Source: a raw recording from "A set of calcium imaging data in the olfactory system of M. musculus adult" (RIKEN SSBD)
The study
In vivo two-photon GCaMP imaging of the adult mouse olfactory system (sensory neurons, their axon terminals in glomeruli, mitral/tufted cells), comparing activity under different nasal airflow and odors at several dilutions.

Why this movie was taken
It is one recording of many, not chosen for what it shows, and may be uneventful. It films mitral/tufted cells in the olfactory bulb (dendrites in glomeruli, inferred) with amyl acetate 1:10000 and continuous airflow instead of sniff pulses (both inferred from labels). GCaMP variant is not recorded. Both panels show the same 509 x 24 µm strip, 0.66 µm per pixel. Top, gray: fluorescence, lightly smoothed. Bottom: dF/F against the mean of 41-46 s, 4 µm blur: black no change, red +30%, yellow +80%, white +150% or more, blue -25%, cyan -50%. There are 188 frames, 0.106 s apart, each the mean of 3 scans, covering 41.0-60.8 s of 315 s. Odor onset, first of six, is inferred at about 48 s, not recorded; the odor may be pulsed. No motion or bleaching correction; detector offset not subtracted.

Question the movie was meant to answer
Does mitral/tufted cell fluorescence change around odor presentation under continuous airflow, and if so where and with what timing?

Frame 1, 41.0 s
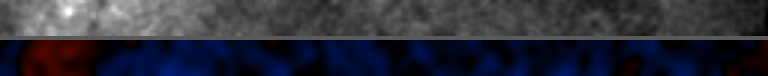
Mitral and tufted cells are the output neurons of the olfactory bulb. In mouse, each typically sends its apical dendrite into one glomerulus, where it receives glutamate from sensory axons that all express the same odorant receptor. Periglomerular and granule cells inhibit them, so an odor can raise their calcium in some glomeruli and lower it in others. GCaMP reports that calcium, which enters with dendritic spikes and synaptic input. Inhalation normally delivers odor in pulses and also drives mechanosensitive sensory neurons; continuous airflow probably removes much of that rhythm, so the experiment asks what dilute amyl acetate evokes without it.

The strip is long enough to cross several glomeruli, which are typically 50-100 µm wide in mouse, but it is too thin to outline them. The cells are in their pre-odor state, about 7 s before the inferred onset, and are not uniformly quiet. Neuropil near one end has the highest resting fluorescence, reflecting denser dendrites, more indicator or higher calcium. Within it, a patch about 50 µm wide, plausibly part of one glomerulus, sits modestly above its own 41-46 s mean, while much of the remaining strip is slightly below. Ongoing spontaneous activity could explain this, but a single frame cannot exclude slight tissue movement.

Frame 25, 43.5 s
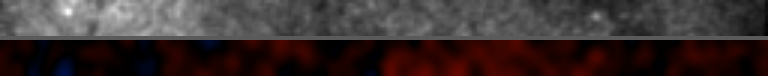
Before the inferred odor onset, the mitral/tufted dendrites fire brief spontaneous calcium bursts confined to particular stretches of neuropil. At about 42.7 s a stretch roughly 140 µm long rises together, by about 20% on average in its brighter half (up to 30% in places) and 14% in the rest. By 43.0 s it is back at its mean. That is quick for GCaMP, so the burst was probably short.

The rise stops abruptly at both ends, and the patch raised at 41.0 s ended at the same dark gap, which fits glomerular borders. At this length, and with a step in resting fluorescence inside it, the stretch could be two neighbouring glomeruli sharing excitation. A nearby bright spot stayed in place during the burst, which argues against sideways movement. Residual breathing-related input or intrinsic network bursting could drive it. Half a second earlier, at 42.1-42.2 s, the neighbouring group beyond the far border was about 5% up while this stretch was 5-8% down, a shift within the usual fluctuation.

By 43.5 s that stretch is near baseline, while much of the other half is weakly raised, barely beyond the usual fluctuation. Because the reference period includes this activity, shallow dips need not mean inhibition.

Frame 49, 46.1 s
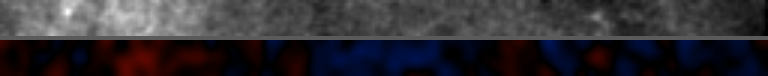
Spontaneous activity continues before the inferred odor onset, with neighbouring groups of mitral/tufted dendrites active at different times. At about 44.0 s a roughly 145 µm stretch starting at the dark gap rises by only about 8% in its brighter half and 5% in the rest. It matches the 42.7 s burst in place and extent, is less than half as large, and is over by 44.1 s. This repeat supports a recurrent drive shared along the stretch, perhaps residual breathing-related input or network bursting.

At 45.1-45.2 s the adjoining 100 µm or so rises by about 8-9% while the first stretch stays near or below its mean, and this is gone by 45.4 s. It begins where the first stretch ends, supporting a functional border, probably glomerular. The opposite arrangement holds at 44.0 s, when the adjoining group is about 7% low.

The first stretch dips by 6-10% at 45.7 s and is weakly raised again, by up to 7%, at 46.0-46.1 s. Inhibition could contribute to the dip, but so could a reference raised by bursts. A small spot far from the gap fades and returns, so slight focal movement remains possible.

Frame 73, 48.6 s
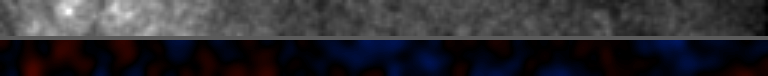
Neighbouring groups of mitral/tufted dendrites burst in succession, then quieten around the inferred odor onset, with no odor response yet. At 46.4-46.5 s the adjoining 100 µm stretch rises by about 9%, as at 45.2 s, while the first stretch is slightly below its mean and sinks further by 46.7 s. By 46.9 s this reverses: the first stretch rises by about 13% along its whole length, and its neighbour dips by 5-7% until 47.4 s. The first burst fades more slowly than before, with a small second rise at 47.4 s, and is gone by 47.8 s.

Both groups switch at the same narrow dark line, strengthening the case for a glomerular border. Over the whole pre-odor period the two tend to move oppositely (correlation about -0.4), which suggests different sensory inputs or local bursting rather than one synchronous breathing drive. Lateral inhibition could produce the opposition; in anesthetized mice strong lateral inhibition is sparse, so it may link some neighbours and not others [PMC6367436].

At 48.2 s much of the half beyond that border is slightly low, and by 48.6 s only weak, patchy changes remain. Odor may not yet have reached the epithelium, or the response may be too small to see.

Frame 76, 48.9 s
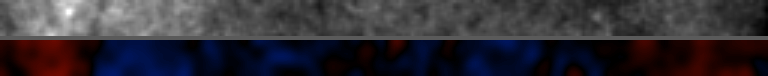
The mitral/tufted dendrites in the patch at the high-resting-fluorescence end, beyond the dark gap, now rise slightly together, in what could be the first odor-evoked activity. They are at their mean at 48.7 s, then about 6-7% above it across about 60 µm at 48.8-48.9 s. The rise stops at the gap and the bright spot inside the patch stays put, so shared input to one glomerulus explains it better than movement.

Across the gap, the first stretch falls 4-7% below its mean from 48.7 s and stays there. Because this dip precedes the patch's visible rise, inhibition driven by that patch is not clearly its cause; a burst-raised reference remains possible. At the opposite end, about 90 µm of neuropil also rises, by some 4% after lying a few percent low.

The timing, just under 1 s after the inferred onset, suits odor arrival, but both rises are still within the range these places show spontaneously. A rise that grows or persists would favor odor.

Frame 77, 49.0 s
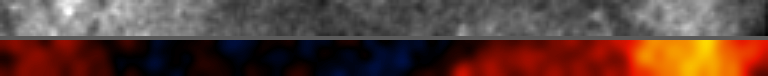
The mitral/tufted dendrites near the low-fluorescence end, opposite the first patch, now give the strongest rise so far and the best candidate for an odor response. The weak rise there at 48.9 s was probably its foot: within about 0.1 s, a stretch roughly 80 µm wide jumps to about 55% above its mean (40-70% across its width), nearly three times the largest spontaneous burst. Its width and fairly sharp inner edge suit one glomerulus (median effective diameter in mouse about 78 µm [PMC12686850]) whose dendrites receive a synchronous sensory volley and fire together.

The next 120 µm or so toward the middle rises by only about 16%, probably as one or more other glomeruli with weaker or later input, though shared neuropil or out-of-focus signal could contribute. Beyond it, the middle and the first stretch stay near their means, so the tissue is not brightening as a whole.

The first patch has also grown, from about 7% to 13%, now above any of its earlier bursts, so it may be responding to odor as well, though weakly. Timing about 1 s after the inferred onset favors odor, but a repeat is needed.

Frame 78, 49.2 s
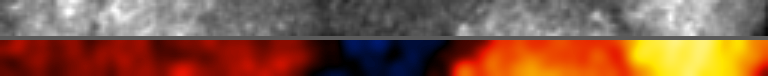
The mitral/tufted dendrites are now driven harder at the far end and recruited across the first stretch, while the group between them stays silent. At the far end, the strongest glomerulus climbs from about 55% to 88% above its mean, with its center above 100%. The 120 µm beside it goes from about 16% to 44%, still ending sharply on its inner side, so these dendrites are probably active themselves rather than just catching out-of-focus light. Growth well past the spontaneous bursts, about 1 s after the inferred onset, strengthens the case for odor.

The first stretch switches within about 0.1 s from near its mean to 17-19% up, beginning at the dark gap and ending near its usual border. That matches its pre-odor bursts, so it may be a weak, later odor response or another spontaneous burst. The first patch edges up to about 15%.

About 80 µm of the adjoining group stays slightly below its mean, probably because its receptor responds poorly to this odor; lateral inhibition is possible but unproven.

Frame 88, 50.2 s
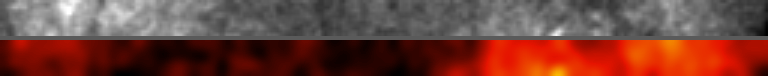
The mitral/tufted dendrites now look odor-driven, and the response comes in waves. The strongest glomerulus peaks at about 93% at 49.3 s, dips to 62% at 49.6 s and recovers to 89% at 49.8 s. The 120 µm group beside it peaks at 66% at 49.4 s, dips to 48% and returns to 63% at 49.9 s. The first stretch reaches 35-44% at 49.4-49.5 s, twice its largest pre-odor burst, dips to about 23% at 49.7 s, recovers by 49.9 s and is near its mean by 50.2 s. The patch beyond the gap also responds, reaching about 25% at 49.3-49.4 s, nearly three times its pre-odor maximum.

The strongest glomerulus leads the 120 µm group and the first stretch by about 0.1 s, in both rise and dip. This order speaks against whole-tissue movement and fits earlier firing where drive is stronger, although the weak patch rises just as early. The spacing of roughly 0.5-0.6 s suggests pulsed odor, a remaining airflow or breathing rhythm, or network bursting.

The middle group joins late and out of step: it rises by 13-16% at 49.6-49.7 s, falls as its neighbours recover, and rises again at 50.0 s as they begin to fall. It is therefore recruited itself rather than lit by scattered light, perhaps released from inhibition by its neighbours. By 50.2 s the far-end groups have fallen to about 30-35%, as input weakens and calcium is cleared.

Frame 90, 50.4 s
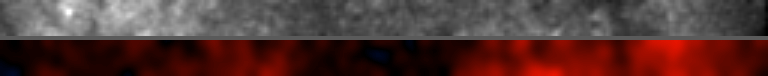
The second wave of odor-linked activity is ending, and calcium is falling quickly in the mitral/tufted dendrites that responded most. Over about 0.2 s the 120 µm group near the far end drops from about 32% to 15% above its mean, and the strongest glomerulus from about 36% to 18%. Both lose about half in that time, so the glomerulus that responded most does not hold its signal longer. Both still sit above baseline, so some firing or uncleared calcium probably remains.

The patch beyond the dark gap also falls, from about 16% to near its mean, while its bright spot holds position. The first stretch differs: it touches its mean at 50.3 s, then by 50.4 s rises to about 5% in its brighter half and 10% in its dimmer half. These opposing changes argue against focus loss across the whole strip. The small rise comes about 0.5 s after the second wave's peak there, where a third wave would be due, but it is within spontaneous fluctuation.

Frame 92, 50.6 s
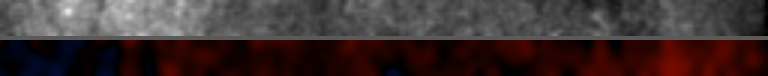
The mitral/tufted dendrites are returning to rest as the second wave runs out. The strongest glomerulus falls from about 18% to 14% and then 9% above its mean, and the 120 µm group beside it from 15% to 5%. The decline slows as it nears baseline, as expected if firing has largely stopped and the remaining calcium is being cleared and released from GCaMP. The glomerulus that rose highest is also last to settle, partly because it had more calcium to clear; weak continuing input is possible.

The rise in the first stretch at 50.4 s fades to a few percent, so it did not grow into a third wave like the first two. At the earlier spacing of roughly 0.5 s it came when one would be due, so it could be a failed third cycle, but the far-end groups kept falling through it. Either the odor drive has ended or the rhythm was irregular.

The patch beyond the dark gap slips 2-3% below its mean while its bright spot stays put, which is within the pre-odor fluctuation.

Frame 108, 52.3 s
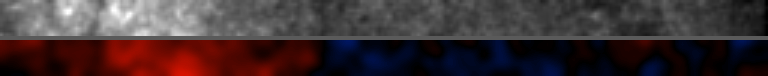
The mitral/tufted dendrites have returned to their pre-odor pattern: the odor-linked activity has ended and local bursting has resumed. By 51.0 s the glomeruli near the far end are close to their means, and afterwards they only fluctuate weakly, so their response lasted just under 2 s. Brief odor delivery, sensory adaptation or inhibition could have ended it.

The first stretch bursts again at 51.6 s, by about 10% in its brighter half and 5% in the rest, while the adjoining group is about 5% low. That group then rises weakly, by about 5%, at 51.8 s, again out of step. The first stretch is slightly low at 52.0 s and by 52.3 s bursts more strongly, to about 17% in its brighter half and 9% in the rest. It stops at the same narrow border as the earlier bursts, while the far end stays near baseline. This supports a recurrent local drive, and means some of the stretch's activity during the odor period may have been spontaneous too, though it was more than twice as large then.

The patch beyond the dark gap rises by about 6% with the 52.3 s burst, its bright spot in place, which is within its usual fluctuation and weak evidence of shared drive.

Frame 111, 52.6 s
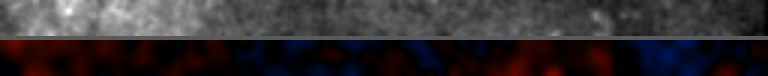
The mitral/tufted dendrites of the first stretch finish their burst, and their calcium returns almost to baseline within about 0.3 s. The brighter half slides from about 17% to 11% and then to 2% above its mean, while the dimmer half, which rose about half as much, is near baseline by 52.5 s. A smooth fall with no second rise fits a short volley followed by calcium clearance and a fairly fast indicator. Because the bright spot across the gap stays put, movement is an unlikely cause.

The adjoining group beyond the border stays slightly low, by about 4%, during this decay and returns to mixed values by 52.6 s. Lateral inhibition could produce that, but a burst-raised reference still could too.

At 52.6 s part of the neuropil toward the far end rises by only about 3%, up to 14% in small spots, while the region beyond it has been a few percent low since 52.5 s. This is within the usual fluctuation, and a small bright structure there changes appearance, so a slight focal shift is possible.

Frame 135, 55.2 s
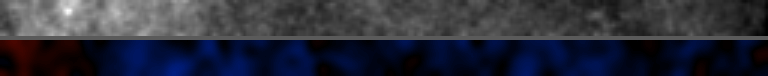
The mitral/tufted dendrites are in a quieter spell, broken mainly by the patch beyond the dark gap. The weak rise toward the far end at 52.6 s fades without becoming a burst, and by 53.9 s most of the strip sits slightly below its mean. For the first stretch the burst-raised reference can explain this, but the far-end groups barely burst before the odor, so lingering inhibition or uncorrected bleaching may add to it there.

The patch rises to about 10% at 53.3 s, with the first stretch only 4-6% up beside it. It is 5-7% low at 53.6-54.2 s, then climbs to about 10% again at 54.7 s and partly subsides by 55.2 s. The second rise stops at the gap while the first stretch is 5-9% low, so the two sides can be driven separately. The first stretch has its own small rise, about 7%, at 53.7 s, when the patch is low. The bright spot holds position, arguing against sideways movement.

Because this patch rises to about 10% on its own without a clear odor cue, its first 6-7% at 48.9 s could not alone identify odor; its 25% at 49.3-49.4 s still stands well clear of these bursts.

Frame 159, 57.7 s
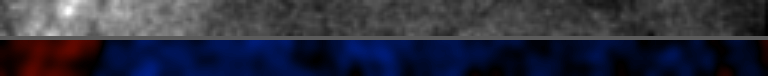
The mitral/tufted dendrites show small local bursts, now less strictly alternating. At 55.3-55.5 s the inner part of the 120 µm group near the far end rises by up to 10% while the middle group and the first stretch are about 8% low. At 55.9-56.0 s the adjoining 100 µm group rises by about 8% from its usual border. The first stretch is near its mean then and drops to 6-10% low only at 56.2 s, so the two do not simply mirror each other here. By 56.5 s the adjoining group is about 6% low while the first stretch is barely raised, by 2-3%. The pattern resembles the pre-odor one and probably reflects local inputs and circuitry rather than the stimulus.

The patch beyond the dark gap gives the largest burst of this spell, about 11% at 56.7 s, stopping at the gap while everything beyond it is low. It rises again by about 7% at 57.7 s, once more without the first stretch. Its bright spot blurs and sharpens in place, so a slight focal shift could contribute.

The strongest far-end glomerulus never rises more than about 3%, so no second odor response is evident.

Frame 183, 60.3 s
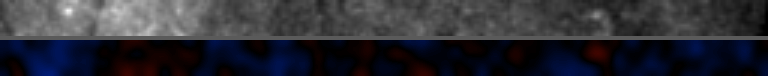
The mitral/tufted dendrites are close to rest, with only weak, brief local activity and no second odor response. The rise in the patch beyond the dark gap has ended by 58.2 s, when nearly the whole strip sits 5-10% below its reference. The far-end groups have settled about 4% low although they barely burst in the reference period, so slow bleaching or a lower resting calcium level probably contributes.

The clearest event is at 58.7 s, when the first stretch rises by 5-7%, most next to the dark gap. The patch follows with about 7% at 58.9 s and holds about 6% at 59.4-59.6 s, while the middle group falls to about 12% low and the first stretch then drops to 10-13% low at 59.8 s, its deepest trough. The patch and the first stretch therefore mostly act separately, as before. The troughs could reflect inhibition or simply a pause in spontaneous firing. The strongest glomerulus stays below its mean, unlike at 49 s when it led.

By 60.3 s only the brighter half of the first stretch is faintly raised, within usual fluctuation. A small bright structure toward the far end also brightens, but it has changed appearance before, so slight focal movement may explain it.

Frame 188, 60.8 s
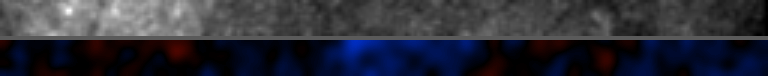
The mitral/tufted dendrites in the brighter half of the first stretch fire another short burst, and the adjoining group beyond the border falls quiet. The burst averages about 8% at 60.4 s, up to about 19% locally, is strongest right beside the dark gap and is mostly gone by 60.5 s. The dimmer half barely joins in, which hints that this stretch holds two glomeruli that only sometimes fire together, though one small burst is thin evidence. A small spot within the burst brightens too, probably a dendrite or cell body, while the bright spot across the gap holds position.

The adjoining group begins to dip at 60.4 s and is about 10% low by 60.6-60.8 s, across roughly the same 100 µm that bursts as a unit. Its confinement argues against bleaching or whole-strip focus loss as the main cause. It has reached similar lows repeatedly since 57.5 s without a burst next door, so a pause in spontaneous firing explains it at least as well as lateral inhibition.

The far end shows no second response, so the activity near 49-51 s remains the only likely odor response here.

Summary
Mitral and tufted cells receive odor input from sensory axons in glomeruli, and local inhibitory cells shape their output; GCaMP reports the calcium that enters their dendrites. Before the inferred onset (41-48 s), separate stretches of neuropil burst briefly by about 8-20% on average. The first stretch rises at 42.7, 44.0 and 46.9 s, and the adjoining middle group at 45.2 and 46.5 s, so the tissue is active without a known odor.

At 49.0 s the neuropil near the low-fluorescence end switches on. Its strongest glomerulus, as inferred from width and edges, reaches 55% at 49.0 s and 93% at 49.3 s. A neighbouring 120 µm group peaks at 66%, the first stretch at 35-44% and the patch beyond the dark gap at 25%. The middle group rises late, by only 16%, in the troughs of the others. Activity comes in two waves and is near baseline by 51.0 s. Small local bursts then resume (51.6, 52.3, 56.0, 56.7, 60.4 s), with no second large response. The detector offset left in the signal shrinks these percentages, unequally between regions.

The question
Largely yes. Mitral/tufted fluorescence rises around the inferred odor onset, most strongly across about 200 µm near the low-fluorescence end. It is clear from 49.0 s, comes in two waves, and in the strongest glomerulus stays above its spontaneous range until 50.7 s. Every group exceeds its own largest spontaneous burst, the first stretch and the patch by about twofold and the middle group least. The middle's late, opposite timing and the stable position of fixed structures argue against movement.

In the sister recording of the same field, labeled periodic airflow, the same groups respond from about 48.9 s, again in two waves about 0.55 s apart, with the first stretch and patch above 90%. That repeat at the same time supports an odor cause. Outside the odor the two recordings differ: the sister shows a 0.6 s rhythm in step across most of the strip, absent here, as expected if continuous airflow removes the sniff-locked input. Still, this is one presentation per condition, with no blank and no recorded valve time, so true latency and the effect of airflow on response size remain unproven.

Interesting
1. Before the odor the first stretch and the middle group move oppositely (correlation about -0.4) across one fixed border; after it the relation vanishes, and in the periodic-airflow recording they rise together (about +0.76). Sniff-locked input may mask a local opposition, from separate inputs or lateral inhibition. I am confident of the border and unsure of the cause. Correlating all 315 s of both recordings, then blocking GABA receptors locally, would test it.

2. The odor-linked activity comes in two waves 0.5-0.6 s apart, as under periodic airflow. Pulsed odor delivery, a residual airflow or breathing rhythm, or network rhythm could cause this. The strongest glomerulus leads by about 0.1 s, but the weak patch rises just as early, so strength alone does not set the order. Confidence is low to moderate, from two cycles. Recording respiration and odor concentration, and comparing all six presentations, would test it.

3. The two halves of the first stretch usually burst together, but at 60.4 s the dimmer half barely joined. They may be two glomeruli with partly shared excitation. Confidence is low, from one small burst. Mapping glomerular borders with a sensory-axon label, and imaging a wider field with several odors, would show whether they are distinct.

